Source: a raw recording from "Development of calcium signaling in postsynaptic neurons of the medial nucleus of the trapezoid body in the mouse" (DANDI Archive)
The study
The authors image calcium in the medial nucleus of the trapezoid body (MNTB), an auditory brainstem relay of glycinergic neurons each driven by a giant glutamatergic synapse, the calyx of Held. Slices come from mice aged one day to three weeks, spanning hearing onset at about day 12, and receive transmitter receptor agonists or trains of electrical stimuli.

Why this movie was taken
It is one of many recordings made to compare receptor-driven calcium signals across ages. Here NMDA, agonist of NMDA-type glutamate receptors, is applied to a slice from a female mouse at postnatal day 14; application times and doses are not stored. Widefield GCaMP fluorescence (brighter when calcium rises) is shown for 0-594 s, 199 frames about 3 s apart, binned 3x3. Left: fluorescence at fixed contrast, not corrected for bleaching. Right: smoothed dF/F against the first 40 s, roughly corrected for bleaching using fading up to the last 40 s (dark grey none, black -7.4%, white +22.2%), so slow or lasting changes may be distorted. Motion is uncorrected: paired light and dark edges suggest movement; slowly darkening cells may be bleaching; bands or uniform shifts may be optical. Scale not recorded.

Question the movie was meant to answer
Does calcium in MNTB cells change when NMDA is applied at this age, and if so, when, where and by how much?

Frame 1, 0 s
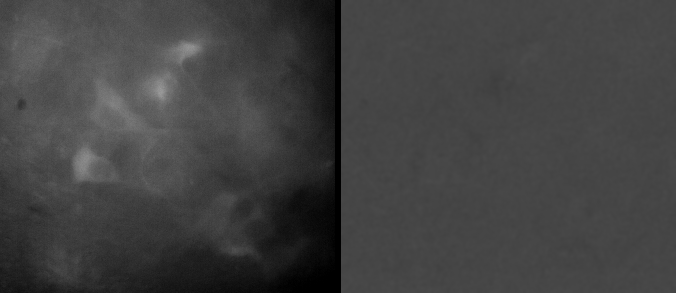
The MNTB is a relay whose glycinergic principal neurons each take their drive from one calyx of Held, a giant terminal that releases glutamate onto AMPA and NMDA receptors around the soma. NMDA receptors pass calcium, but only when agonist and co-agonist are bound and depolarization lifts the magnesium block. Bath NMDA bypasses the calyx and asks how much of this route the postsynaptic cell retains. At P14, about two days after hearing onset, the expected size is open: one study reports NMDA receptor expression falling as this synapse matures, another reports NMDA currents kept but faster (both cited in PMC5541344), with decays near 15 ms in mature mice and rats (PMC4929335). Any rise could also include calcium entering through voltage-gated channels or released from stores, and clearance by pumps, exchangers and buffers should set its decay.

GCaMP marks a handful of cell bodies, some bright and angular, others faint and rounded with dimmer interiors, probably the nucleus excluding the indicator, over haze from out-of-focus tissue. Brightness mixes expression, focus and resting calcium, so the bright cells are not necessarily more active, and cell type cannot be assigned from shape alone. The dF/F map is almost uniformly at baseline, so no cell shows a clear calcium transient as the recording begins.

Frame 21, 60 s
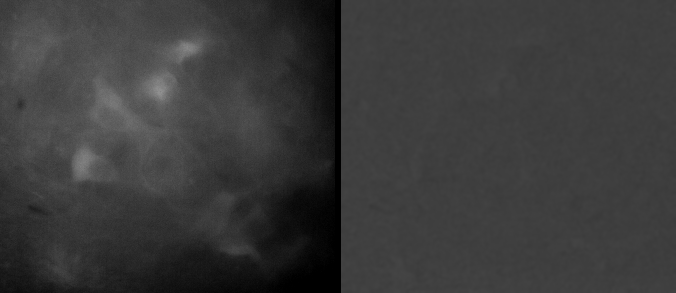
The MNTB cells hold their calcium steady through this first minute: no soma rises above baseline in dF/F, and the bright angular cells and fainter rounded ones keep nearly the same GCaMP signal. The slight dimming is shared by cells and background alike, so it probably reflects bleaching or lamp drift rather than falling calcium. The cell outlines also look a little softer by 60 s, which suggests a small focus shift.

Such quiet fits a slice cut off from the cochlea, where calyces receive no sensory drive and resting principal neurons keep most NMDA receptors blocked by magnesium. Brief single-spike calcium signals could still be missed, since images come only every 3 s and out-of-focus haze dilutes small changes. Because the application time is unknown, this cannot yet be read as insensitivity to NMDA; the agonist may simply not have arrived.

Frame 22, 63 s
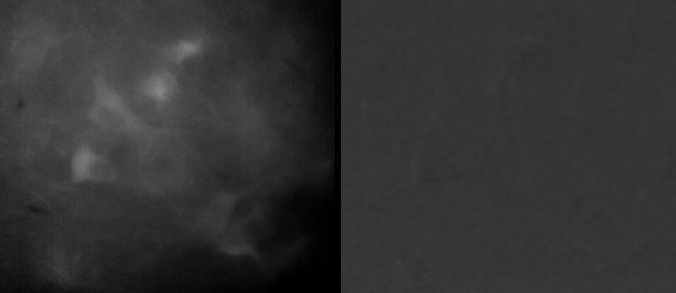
The MNTB cells show no calcium response in these 3 s. GCaMP fluorescence falls by roughly 1 to 2% across the whole field, by about the same fraction in the somata, the haze between them and the dim lower corner, and no cell stands out from its surroundings in dF/F. Calcium leaving neurons should follow individual cells, each with its own starting level and clearance rate, so a step this uniform is more likely a lamp flicker or a change in the bath fluid above the slice. A solution switch could cause the latter, but nothing here shows that NMDA has arrived.

The faint edge beside the bright angular cell suggests a very small shift of the tissue, not a local signal. The neurons therefore still appear to be at rest, with no detectable net calcium entry through NMDA receptors or voltage-gated channels.

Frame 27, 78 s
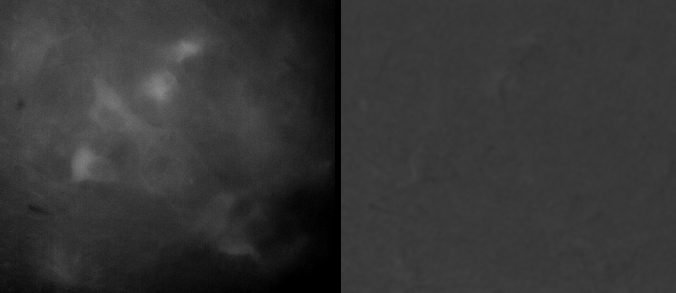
The MNTB cells remain at resting calcium through 78 s, with no soma, bright or faint, rising out of the surrounding haze in dF/F. About half of the field-wide dimming noted at 63 s lifts by the next frame, 3 s later; the rest, roughly 0.6%, stays, in cells and background alike. A partial reversal that fast and that widely shared fits a lamp flicker that settles at a slightly lower output better than calcium leaving cells, though a small lasting optical change in the bath or slice is not excluded.

The faint light and dark edges along the bright angular cells become slightly clearer, which points to slow drift of the slice rather than calcium entering at cell margins. If NMDA had reached these neurons at an effective dose, a response should build within individual somata and outlast single frames. None has, so either the agonist has not yet arrived or the receptor current is still too small, or too blocked by magnesium, to register.

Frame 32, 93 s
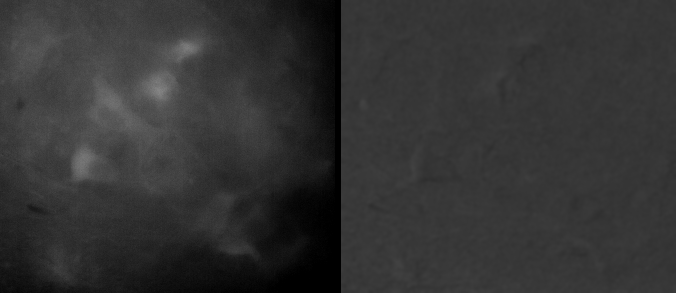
The MNTB cells still hold resting calcium through 93 s: no soma, bright or faint, pulls away from the surrounding haze in dF/F. A slight field-wide dimming appears at 81 s, mostly recovers over the next frames, and returns faintly at 93 s, shared by cells and background. Recurrence of this kind strengthens the case for lamp flicker over a bath change or calcium leaving cells.

The paired edges along the bright angular cells persist and sharpen a little, and a similar mark follows the dark fleck in the tissue, which should carry no calcium signal. That supports slow drift of the slice rather than calcium entering at cell margins.

After a minute and a half, the neurons show no spontaneous calcium transients large or slow enough to be caught here. Whether NMDA has reached them remains unknown, so the quiet says little yet about how many functional receptors they keep at P14.

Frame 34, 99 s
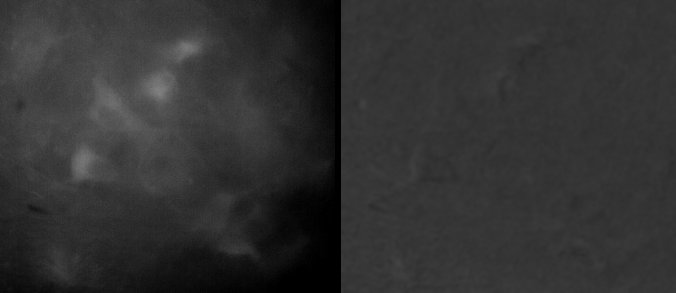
The MNTB cells stay at resting calcium through 99 s, with no soma separating from its surroundings in dF/F. The whole field, somata and haze alike, dims by nearly 1% at 96 s and regains a little over half by 99 s, the same partly reversing flicker seen before and not calcium leaving cells. The edge marks along the bright angular cells look much as before, since the slice creeps too slowly for six seconds to show.

For the biology, this extends the baseline without testing the receptors. Sustained NMDA receptor activation strong enough to outpace pumps and buffers should lift individual somata by different amounts over several frames, and no cell has begun such a climb. Agonist that has not yet arrived and receptor current too small or too magnesium-blocked to detect remain equally possible.

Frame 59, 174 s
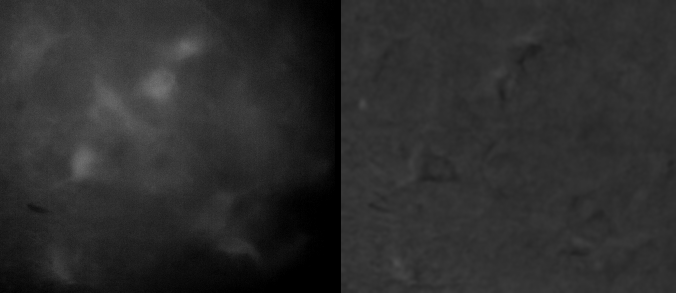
The MNTB neurons still show no calcium rise through 174 s: no soma, bright or faint, climbs above its surroundings in dF/F. The shared signal has instead sagged to nearly 2% below its starting level, partly in a small field-wide step at 165 s that only half reverses, so it probably reflects bleaching and lamp output rather than falling calcium. What builds gradually, most clearly after about 138 s, is a dark rim around the dimmer, rounded part of the lower bright angular cell, with a less darkened centre; weaker outlines appear around other somata. The bright and dim parts share one outline at the start, so this is probably a single soma with its nucleus to one side. Loss of focus would darken the rim, blurring the GCaMP-filled cytoplasm into the dimmer interior. Cell outlines soften in the raw fluorescence, and a dark fleck in the tissue washes out and so brightens in dF/F, supporting this over falling calcium, although some cytoplasmic bleaching could contribute.

Slow swelling of the tissue could drive that drift, which continues partly in depth, but mechanical movement is equally plausible. NMDA-driven entry remains undetected, and small responses near cell edges will now be harder to recognise.

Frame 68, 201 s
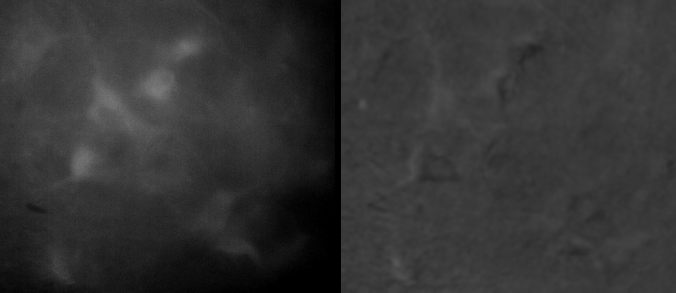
One branched cell, lying between the rounded bright soma and the lower bright angular one, probably produces the first calcium transient of the recording. At 189 and 192 s its body and the start of its processes brighten in both raw GCaMP and dF/F, by only about 2%, while its neighbours do not. The signal is mostly gone by 195 s and returns along the cell and a process at 201 s. Drift would leave paired edges, and lamp flicker would not pick out one cell, so brief calcium entry with quick clearance is likelier.

Spontaneous firing opening voltage-gated channels, or early NMDA-driven depolarization, could cause this; in a glial cell, store release could too. The small size partly reflects dilution by haze.

At 201 s the whole field also rises by about 1%, and by nearly 2% around a blurred cell near the upper edge and over 2% in the branched cell. That unevenness hints at calcium rising in out-of-focus cells and neuropil as NMDA arrives, but one frame cannot exclude flicker; only persistence would.

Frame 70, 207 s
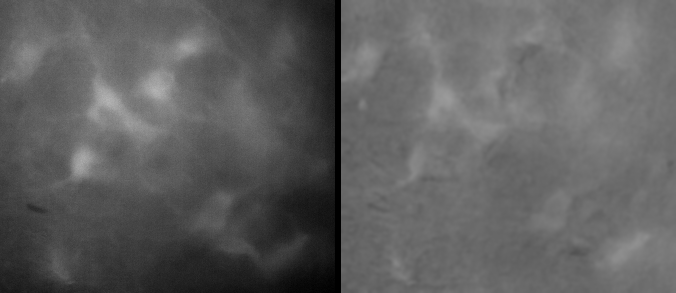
The MNTB tissue now begins a calcium rise across many cells at once, probably because NMDA has arrived. In dF/F, the branched cell and its processes, two faint cells near the upper edges of the field, and an elongated cell beside the dim lower corner separate from their surroundings by 204 s. By 207 s they reach roughly 8-10%, over a field-wide level of about 5-6%. The increase builds over successive frames and differs between cells, so flicker alone cannot explain it, and the old drift edges barely change. This favours the calcium explanation for the 201 s brightening.

NMDA receptor current probably depolarizes the cells, lifting magnesium block and recruiting voltage-gated channels, so entry reinforces itself. The field-wide part may be out-of-focus cells and neuropil, with some optical contribution possible. The brightest rounded and angular somata also pull ahead of the field, to about 7%, but more slowly than the branched cell, perhaps from fewer receptors, stronger buffering or slower agonist access. The branched cell's earlier flicker may have been an early sign, though firing or glial recruitment remains possible.

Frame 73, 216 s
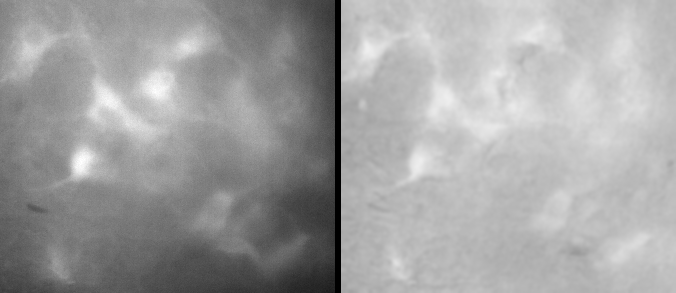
The MNTB tissue drives its calcium up through 216 s, and the rise spreads to more cells. The shared signal climbs from about 5-6% to 15% dF/F, with slightly smaller steps toward the end, while the branched cell, the upper cells and the lower bright angular cell reach roughly 16-19%. The angular cell, already slightly ahead of its surroundings at 207 s, stands out clearly by 213 s together with its thin process: its excess over the haze keeps growing while the branched cell's has nearly levelled off. Uneven agonist access or different receptor densities could explain its slower build-up.

Three more rising frames with cell-specific differences strengthen the case for sustained NMDA-driven entry, probably amplified by voltage-gated channels and outrunning clearance. The slowing may reflect clearance, receptor desensitization or the approach to a plateau. The large rounded dim areas rise little more than the haze, so they may be GCaMP-poor cell bodies or tissue receiving out-of-focus light. Calyx release and glial recruitment could contribute, and so could optical changes from swelling.

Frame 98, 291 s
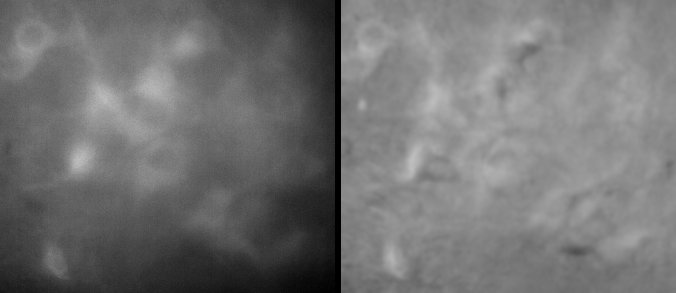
The MNTB tissue passes its calcium peak and begins to recover, as clearance probably overtakes entry. The shared dF/F rise tops out near 17-18% at 225-228 s, about 19 points above the level just before it began, with the branched, angular and upper faint cells near 22%. It is already slipping by 240 s, and falls to about 9% by 291 s, a slower decline than the rise. NMDA washing out, receptor desensitization or calcium-dependent inactivation could each let pumps, exchangers and mitochondria catch up.

A rounded soma beyond the lower bright angular cell emerges gradually and peaks near 240 s, when its neighbours are already falling, with a dimmer centre; then it fades. It could be a late-responding principal neuron, though a focus change may partly reveal it.

From about 231 s, just after the calcium peak, the slice drifts three to four times faster than at baseline and its cells blur more quickly, while another soma shows a clearer ring and a dark fleck washes out. Sodium and chloride entry during NMDA receptor activation can swell cells, so swelling is plausible, but a change in bath flow would do the same. Residual brightness at cell edges is therefore uncertain as calcium. An abrupt 2% darkening along the lower edge at 282 s is shading, not clearance.

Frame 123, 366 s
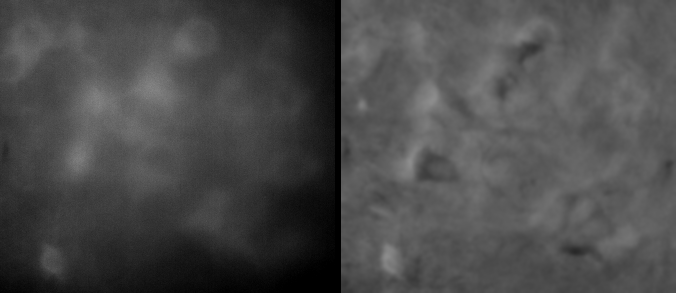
The MNTB tissue continues to recover as clearance outpaces calcium entry. The shared dF/F signal falls from about 9% to roughly 3% by 366 s, fastest until about 315 s and then more gradually, with no second rise. Neurons usually clear brief calcium loads within seconds, so a decline over more than two minutes probably follows fading NMDA drive, through washout or receptor desensitization, with mitochondrial calcium release perhaps prolonging it. The branched cell keeps a few percent of excess at one side of its body, while one of its processes drops below its surroundings.

That drop need not mean calcium below rest: the bright cells blur in raw GCaMP while an upper soma resolves into a clearer ring, so the focal plane is still shifting, and sideways drift continues at about three times its baseline speed. The lowest cell, near the field's edge, stays brighter than its neighbours as it resolves into a compact oval, so refocusing explains at least part of its excess and lingering calcium or swelling cannot be separated from it. The remaining 3% is also uncertain, because the bleaching correction could shift this baseline.

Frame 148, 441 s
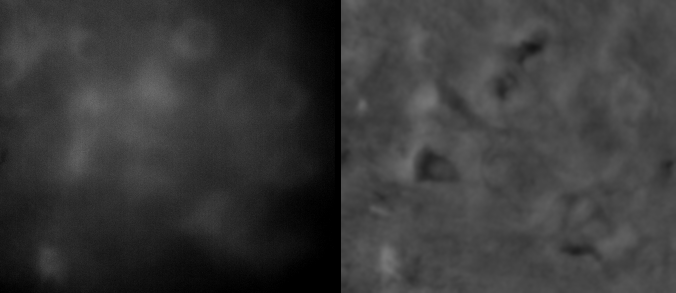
The MNTB tissue continues a slower recovery, with clearance now only slightly ahead of any remaining calcium entry. The shared dF/F signal slips from about 3% to roughly 1% by 441 s, with small flicker on top. No soma starts a new transient. In other neurons, excessive NMDA exposure can cause a delayed, sustained calcium rise as clearance fails; nothing like that appears here, so pumps, exchangers and mitochondria probably still cope. Recovery is probably not complete: raw GCaMP is still no lower than just before the rise, although bleaching should by now have pulled a resting tissue below that level, and the bleaching correction itself helps pull the late signal toward baseline.

The lowest cell loses some of its excess but stays above its surroundings while its outline blurs, so slow clearance and focus change remain mixed. The branched cell's process and the dark outline of the lower angular cell sink further below baseline. With raw outlines softening, continued drift, perhaps with local bleaching, explains this better than calcium falling below rest.

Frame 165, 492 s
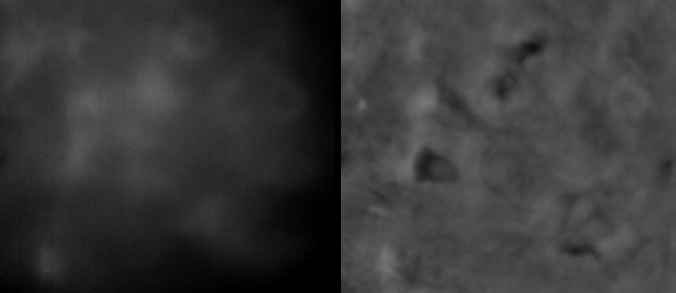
The MNTB tissue holds a nearly steady calcium level, with entry and clearance now close to balance. The shared dF/F signal stays between about 0.5 and 1.5% between 441 and 492 s, varying mainly by small field-wide flicker, and no soma starts a new transient. Raw GCaMP has only now returned to its level just before the rise, though bleaching has continued, so the balance may still sit slightly above rest. The cells show no late calcium overload, but this does not establish that they are healthy or would respond again.

The lowest cell is the main exception: its excess fades further but still stands slightly above its surroundings. Slow extrusion or mitochondrial release could prolong its signal, although its blurred outline keeps a focus change possible.

The dark outline of the lower angular cell and the branched cell's process barely change. They mark where those cells lay in focus at the start, so their constancy fits displaced or bleached structure rather than continuing calcium loss. It does not mean the slice is still: in raw GCaMP the tissue keeps drifting at about twice its baseline speed. The bleaching correction still limits any claim of complete recovery.

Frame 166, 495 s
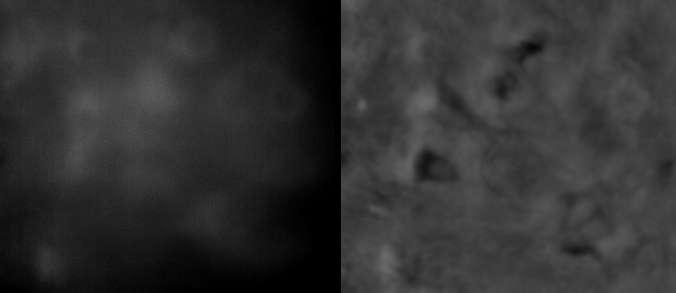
The MNTB cells remain near their late steady level, with no detectable new entry or clearance between 492 and 495 s. GCaMP fluorescence dips by about 1% across somata and haze alike, and no cell body or process separates from its surroundings. The lowest cell dims along with the tissue around it and keeps most of its slight excess, so this step is not its calcium finally being extruded. A drop this uniform within 3 s, after a recovery that had flattened, fits the flicker seen during baseline better than a sudden fall in calcium, though only its reversal would confirm that.

The dark outline of the lower angular cell and the branched cell's process hold their shape, as imprints of the starting image would. The tissue therefore still looks largely recovered from the NMDA response to within about this flicker, which hides any smaller residual entry.

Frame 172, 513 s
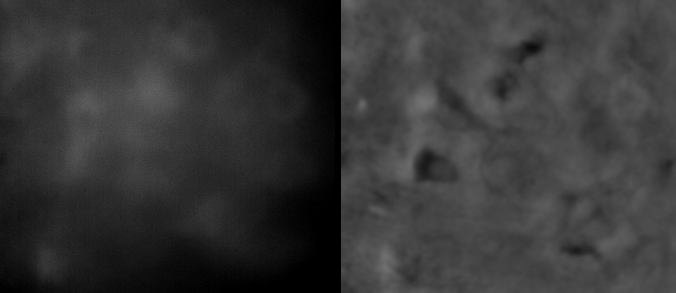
The MNTB cells show no soma or process starting a new transient through 513 s, and no further recovery that can be told from optical steps. About 60% of the 495 s dip lifts by 498 s across cells and haze together, and the shared dF/F signal then holds steady near 0.8%, about 0.3 points below where it stood. A step shared so evenly, and flat on either side, points to lamp output settling lower rather than calcium leaving the cells.

The lowest cell's slight excess shrinks only marginally. Very slow extrusion, a focus change or lasting swelling remain possible. The dark outline of the lower angular cell and the branched cell's process hold steady, as expected for imprints of the starting image, while raw outlines keep drifting and softening.

Any NMDA receptors still active therefore admit no more calcium than pumps and exchangers can match, within the limits of flicker and the bleaching correction.

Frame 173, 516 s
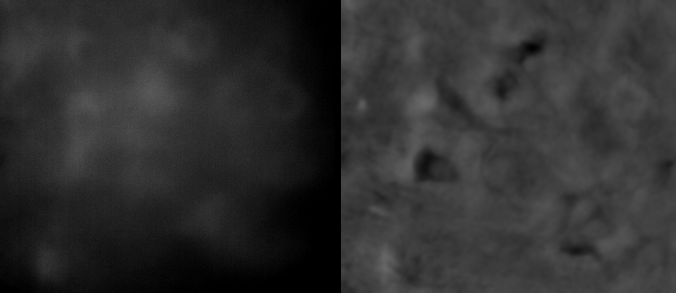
The MNTB cells show no new calcium entry or clearance over these 3 s. GCaMP fluorescence dips by about 1% in somata and haze together, and no cell body or process separates from its surroundings in dF/F. The lowest cell dims along with the neighbouring tissue and keeps its slight excess, so it is not suddenly extruding a leftover load. Cells with different calcium loads and clearance rates would be unlikely to fall in step, and similar dips at 63 s and 495 s half reversed by the next frame, so lamp flicker is again the likeliest cause, pending recovery of this one.

The dark outline of the lower angular cell and the branched cell's process keep their shape. The tissue still appears close to its late balance after the NMDA response, although a small residual entry could be hidden within this flicker.

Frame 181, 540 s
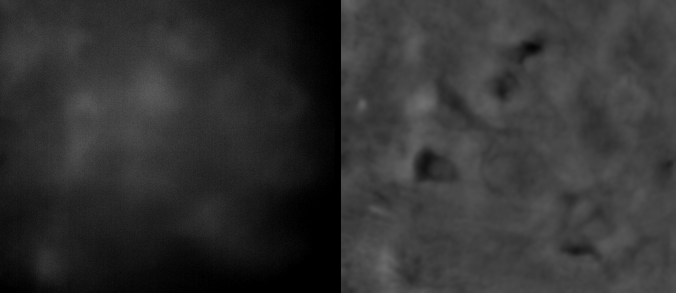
The MNTB cells show no soma or process starting a new transient through 540 s. About half of the 516 s dip lifts by the next frame in somata and haze together; the shared dF/F signal then stays near 0.4-0.5%, again about 0.3-0.4 points lower than before. A second downward step of the same form, with a flat level after it, supports lamp output changing rather than calcium leaving the cells.

The branched cell, which gave the brief signal just before the NMDA response, does not repeat it. Any receptors still active are therefore probably not depolarizing it enough to open many voltage-gated channels, although single-spike signals could be missed at this frame rate.

The lowest cell's slight excess fades a little further while its outline blurs, so very slow clearance and a shifting focal plane both remain possible. The dark outline of the lower angular cell and the branched cell's dark process persist as imprints of the starting image. The bleaching correction is tied to the end of the recording, so a small sustained calcium elevation shared by all cells could still be hidden.

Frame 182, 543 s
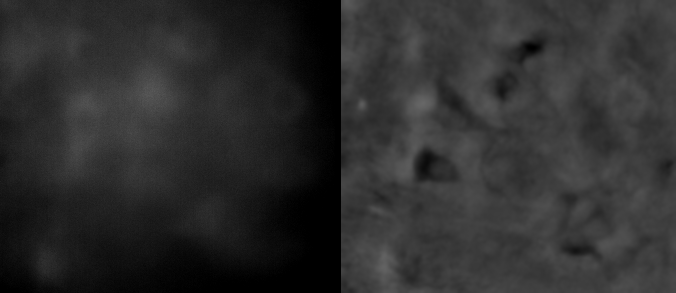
The MNTB cells show no new calcium entry or clearance over these 3 s. GCaMP fluorescence falls by just under 1% in somata, haze and the dimmer tissue near the lower corner alike, and no cell body or process separates from its surroundings in dF/F. This matches the dips at 495 s and 516 s, which both partly lifted by the next frame, so lamp flicker is again likelier than calcium leaving every cell in step, though recovery of this dip has yet to be seen.

The lowest cell keeps its slight excess relative to its neighbours, and the dark outline of the lower angular cell and the branched cell's dark process are unchanged, so no local calcium change is detectable. The tissue still appears close to its late balance after the NMDA response, within the limits of this flicker and the bleaching correction.

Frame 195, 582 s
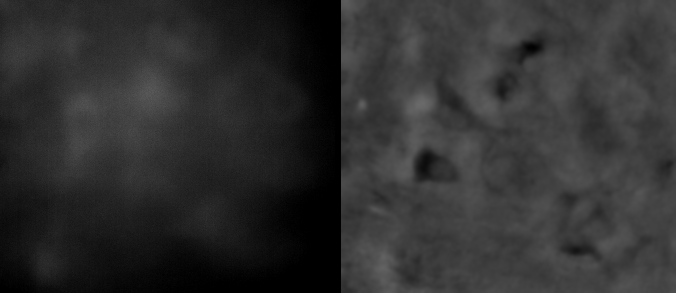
The MNTB cells stay near their late steady level through 582 s, with no soma or process starting a new transient. The 543 s dip mostly lifts by 549 s in cells and haze together, again favouring flicker. Another brief dimming at 570 s is strongest across the lower tissue and gone by 576 s; it crosses cell boundaries, so it is probably optical too. The shared dF/F signal ends this stretch within a few tenths of a percent of zero.

The lowest cell's slight excess now looks fainter and blends more into its surroundings. Very slow clearance is possible, although its blurred outline still allows refocusing. The dark outline of the lower angular cell and the branched cell's process hold steady, but raw GCaMP still drifts and softens, so the slice has not come to rest.

The tissue therefore behaves as if it made one prolonged response, probably to NMDA, and then returned close to baseline. A small lasting elevation cannot be excluded, since the bleaching correction is anchored to these final frames.

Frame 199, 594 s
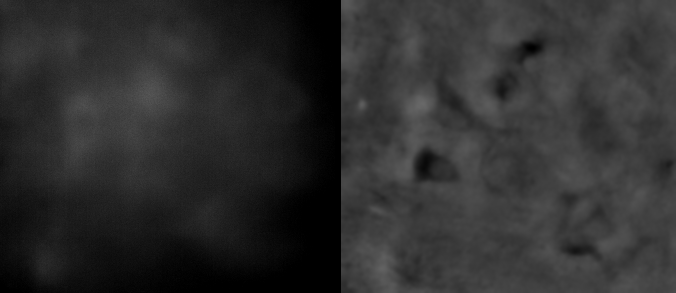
The MNTB cells end the recording without a new calcium transient: between 582 and 594 s, no soma or process separates from its surroundings in dF/F, and the shared signal only wavers within the usual flicker. The lowest cell's slight excess, the dark outline of the lower angular cell and the branched cell's dark process stay put, so no clearance is measurable over these 12 s.

Across the movie, this P14 tissue made one prolonged response. It began around 201-204 s, peaked near 17-18% at 225-228 s, about 19 points above the level just before it, ran higher in several cells, and mostly declined by about 366 s. That course fits NMDA receptors still able to drive calcium entry after hearing onset, probably with help from voltage-gated channels, before agonist washout or desensitization let clearance win. The slice also drifted faster from just after the peak and never quite settled, as swelling or a change of bath flow could produce. Without application times or a receptor blocker, NMDA as the cause remains an inference, and haze hides how much came from principal neurons, glia or neuropil. Full recovery also stays unproven, because the bleaching correction uses these last frames.

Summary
MNTB principal neurons normally receive glutamate from a calyx of Held. Bath NMDA bypasses that terminal, and NMDA receptor current can depolarize the cell, relieve its own magnesium block and recruit voltage-gated calcium channels. Pumps, exchangers and mitochondria oppose this entry.

The cells held resting calcium for about three minutes, while bleaching and small lamp steps lowered the shared signal by nearly 2%. A branched cell brightened weakly at 189-192 s. From 201-204 s calcium rose across the tissue, with several cells reaching 16-19% dF/F by 216 s. The shared signal peaked near 17-18% at 225-228 s, with several cells near 22%, then fell to about 9% at 291 s and 3% at 366 s. It slid from about 1% at 441 s to zero at the end, largely in small field-wide optical steps, without a second response.

From about 231 s the slice drifted three to four times faster than before and lost focus, and it was still moving at the end; swelling or bath flow could do this. By 513 s most cells in focus at the start had blurred. The dark cell shapes left in dF/F therefore probably record displaced or bleached structure, not calcium below rest.

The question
Partly answered. Calcium very probably rises in MNTB tissue at P14. No cell rises up to 174 s, the main rise runs from 201 to 216 s, the peak falls at 225-228 s, and decline is clear by 291 s. Raw GCaMP rises by about 20% between 198 and 228 s, so the bleaching correction did not create the response. It comprises a shared rise of about 19 points above the level just before it, plus a few percent more in several cells; background was not subtracted, so true fractional changes are probably larger.

NMDA is the likely cause, but no application time or receptor blocker confirms it. Two other P14 slices and a P7 slice given NMDA, and an AMPA recording from this mouse, also rose between about 150 and 180 s, whereas a P21 slice given NMDA showed no shared rise; this fits a drug arriving at a similar time in each, not a routine imaging artefact. Haze, drift and uncertain cell identity prevent reliable values for single principal neurons. Complete recovery is unproven: raw GCaMP took until about 465-490 s to return to its level just before the rise, despite continued bleaching. Single slices cannot establish a developmental trend.

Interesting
1. The branched cell brightened about 10 s before the shared response and then led it. It may have been exposed first, have been more excitable, or be a glial cell. Confidence in the event is fairly high, in its cause low: the signal was about 2%. Faster confocal or two-photon imaging with cell-type markers, repeated with tetrodotoxin, could separate these.

2. Cells built up at different speeds: the branched cell's excess over the haze had nearly levelled off by 210-213 s, the lower bright angular cell's was still growing at 216 s, and a soma beyond it peaked only at 240 s. Receptor density, magnesium block or agonist access could differ. Confidence is moderate for the first difference, low for the second because focus changed. Local NMDA puffs with whole-cell recording, in normal and low magnesium, would test this.

3. Calcium rose in under 30 s but took over two minutes to decline. Lingering agonist, desensitization or mitochondrial release could shape this. Confidence in the asymmetry is fairly high, in its cause low. A dye tracking bath exchange, brief puffs, an NMDA receptor blocker added mid-decline, and mitochondrial calcium imaging could distinguish them.

